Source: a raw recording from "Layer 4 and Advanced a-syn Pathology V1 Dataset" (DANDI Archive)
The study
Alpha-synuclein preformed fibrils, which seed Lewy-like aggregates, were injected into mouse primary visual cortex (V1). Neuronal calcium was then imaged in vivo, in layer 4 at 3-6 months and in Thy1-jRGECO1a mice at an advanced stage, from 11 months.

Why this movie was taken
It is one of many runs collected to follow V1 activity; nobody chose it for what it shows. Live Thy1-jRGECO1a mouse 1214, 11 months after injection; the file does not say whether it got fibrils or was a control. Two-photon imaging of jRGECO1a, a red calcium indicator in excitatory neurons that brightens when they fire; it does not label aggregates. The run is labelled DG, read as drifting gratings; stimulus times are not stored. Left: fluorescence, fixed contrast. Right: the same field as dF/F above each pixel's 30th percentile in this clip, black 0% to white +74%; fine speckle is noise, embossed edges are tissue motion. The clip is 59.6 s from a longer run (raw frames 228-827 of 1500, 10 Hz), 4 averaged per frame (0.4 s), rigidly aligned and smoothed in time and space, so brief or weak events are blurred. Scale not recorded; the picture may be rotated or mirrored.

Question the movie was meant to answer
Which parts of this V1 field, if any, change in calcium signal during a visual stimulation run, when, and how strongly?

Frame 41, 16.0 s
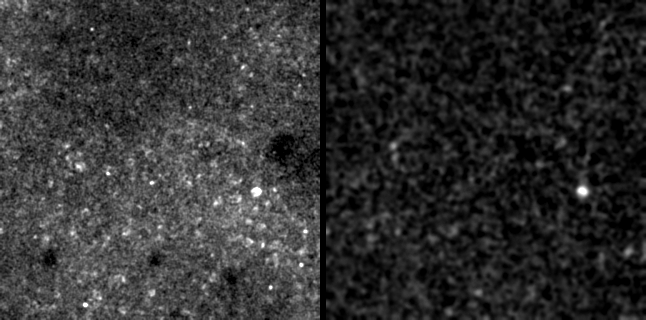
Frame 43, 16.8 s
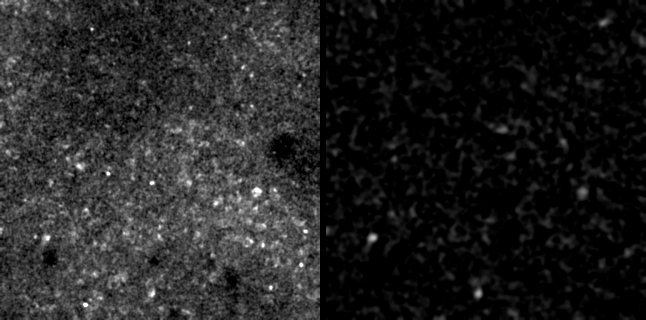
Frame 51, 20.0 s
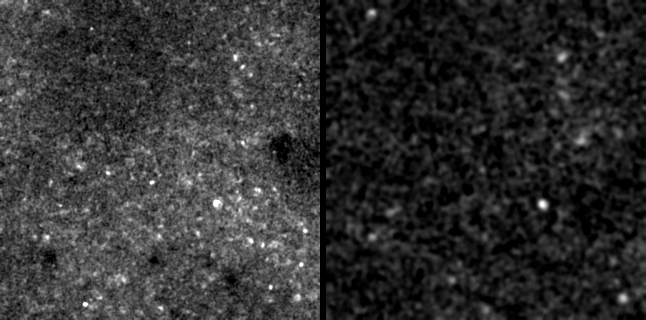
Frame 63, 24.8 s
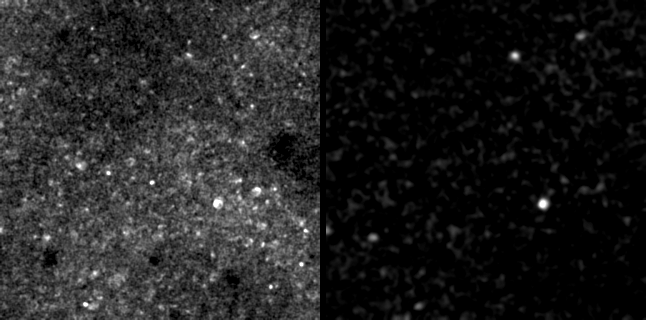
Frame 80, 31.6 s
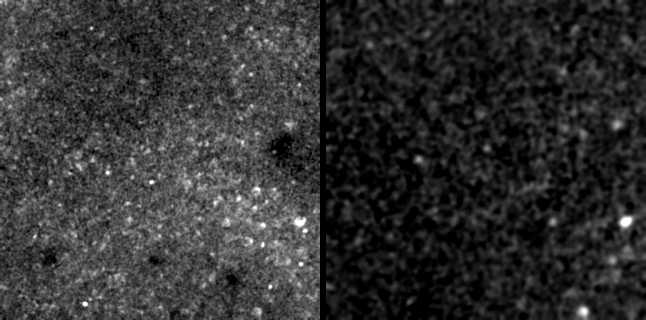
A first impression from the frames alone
One low-left neuron appears locked to the 4 s beat over four consecutive cycles. Seen: comparing positions, the notes' 'low-left cell' is two neighbours. One is active at 3.2-5.6, 50.8-51.6 and 54.4 s. The other is on at 16.4-16.8, 20.0-20.8, 24.8-25.2 and 28.8 s and is absent or weak at 22.0, 23.6, 27.2 and 30.4-32.0 s. It fires again at 44.0 s. Its onsets fall at or just after the neuropil rises at 16, 20, 24 and 28 s. Most strong cells here do not repeat on every beat. Inference: it could be a broadly tuned cell, or one driven by stimulus onset over four successive gratings, and so a single-cell counterpart to the neuropil rhythm.

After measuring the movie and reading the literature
Neuron joins half the beats of 4-second rhythm
In a mouse's visual cortex, one neuron brightened in step with a 4-second rhythm on 8 of 15 beats; the rhythm is probably the pace of the visual stimuli, and 8 of 43 active spots in the field kept to it.

What could not be tested comes first. Stimulus times are not stored and the clip shows each presumed stimulus once or twice, so neither the stimulus cause nor the tuning of this cell is shown. The predicted restart at 64.4 s falls after the clip.

The timing itself is real. The low-left signal comes from two cells 13 pixels apart. With local neuropil removed, the lower cell, A, rises 41-57% at 16.8, 20.8, 24.8 and 28.8 s, and again at 8.4, 36.4, 44 and 56.4 s. These eight events, in fifteen beats, share one phase of a 4.0 s cycle (R=0.91, p=0.0001). The four outside the reader's window do so with weaker support (p=0.034), and the upper cell, B, does not lock (p=0.85). Jittering A's own intervals never reproduces the locking in 5,000 draws, and periods of 3.8 s or less and 4.1 s or more fit clearly worse. The result hardly depends on neuropil subtraction.

The rhythm is probably the pace of the stimuli. Field fluorescence peaks at 4.0-4.1 s in four of four grating runs and in neither spontaneous run. Locked cells appear in this run (8 of 43), in mice 1215 (11 of 20) and 1232 (5 of 20), and in no spontaneous run (0 of 27, 0 of 15). Against this, the other grating run of the same mouse has none among 47. The cell pattern repeats after about 48 s in both grating runs of this mouse, which suggests twelve 4 s slots. It repeats at 40 s in mouse 1215, so the loop is not general. A follows the 48 s repeat best at 48.0 s (r=0.70) and poorly at 48.8 s.

The reader's idea of a single-cell counterpart to the neuropil rhythm is only partly supported. A shares the phase but skips nearly half the beats, including strong neuropil rises at 32 and 48 s. Its response tends to be larger when the neuropil rise is smaller (r=-0.60, 14 beats), and its second response starts ahead of its beat. A broadly or weakly tuned neuron with variable responses is the simplest account; an onset response with failures remains possible.

Frame averaging and smoothing could blur onsets but do not create locking in the spontaneous runs processed the same way. Such cells are expected: Thy1-jRGECO1a neurons in V1 answer gratings, single trials vary, and neuropil is more reliable than cells. The dataset's own paper was not found. Nothing ties this one cell to synuclein.

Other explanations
1. Onset-driven cell, a single-cell counterpart of the neuropil beat, as the reader suggested (about 8%). For: phase. Against: A skips large neuropil beats at 32 and 48 s; its zero-lag correlation with the field mean is -0.11; across 14 beats its response is larger when the neuropil rise is smaller (r=-0.60; neuropil subtraction could contribute). Onset responses with failures are not excluded.
2. Intrinsic rhythm or chance (about 4%). Against: both timing nulls and no locked spot in 2 of 2 spontaneous runs. For: the stimulus log is absent.
3. Neuropil contamination (about 1%). Against: A rises up to 0.57 against about 0.1 in its annulus, insensitive to factor 0-1.5; B does not share it.
4. Light leak, motion or focus (about 1%). Against: compact cell-sized spot, B unaffected, little lateral motion. The darkest pixels do carry a 4 s component (1.6 against 4.2 units), so a small leak into the field mean is not excluded. Axial motion not measured.
5. Processing (about 1%). Averaging 4 frames to 0.4 s, 1-2-1 smoothing and spatial smoothing could blur onsets and alias a fast signal near 2.25 or 2.75 Hz, but identical processing gives no locked spots in the spontaneous runs, and A's events last over 1 s. The 30th-percentile baseline affects only the right panel; timing was measured on the left. The 59.6 s excerpt limits each slot to one or two views.

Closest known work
PMC6181368 (passages opened), nearest: Thy1-jRGECO1a V1 neurons respond to drifting gratings of 8 directions, 52% of cells in the transgenic mice responsive. Same indicator and area; differs in known stimuli, averaged trials and no fibril study.
PMC5955581 (passages opened): mouse V1 excitatory neurons include tuned and untuned cells, and tuning curves explain little single-trial variance. Same kind of irregular response; no synuclein.
PMC5519560 (passages opened): V1 neuropil answers gratings more reliably than cells. Fits a steady neuropil beat with a cell that skips beats; different indicators.
PMC6448874 (passages opened): two-photon grating tuning in V1 at 10 Hz, with the monitor shuttered against light leak; no pathology.
PMC8643497 (passages opened): fibril-seeded mice, raised activity in somatosensory cortex; not V1, no gratings.
Left as new: only that this unlabelled run contains such a cell and a 4 s sequence.

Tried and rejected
Neuropil contamination: rejected. Lateral motion: rejected. Uniqueness of A: rejected, 8 of 43 spots lock at p<0.01. A as a copy of the neuropil beat: came out against, r=-0.60 over 14 beats. A common 48 s loop in all grating runs: rejected for mouse 1215. Following A into other runs of the mouse: outside the overlap. Restart at 64.4 s: after the clip ends, not testable.
Measurements against or weak: 0 of 47 locked spots in the other grating run of mouse 1214; only p=0.034 on the four events outside the reader's window; A's lag correlation drops to 0.18 at the population's best lag; phase R falls to 0.75 at neuropil factor 2. The background-spot control is weak: few spots have four events; 0 of 4 pass in this movie, but 4 of 7 at p<0.05 (1 at p<0.01) in the spontaneous run of mouse 1214 and 2 of 12 in mouse 1215's grating run. Lag 48.8 s was picked as the best, though 48.0 and 48.4 s also exceed chance.

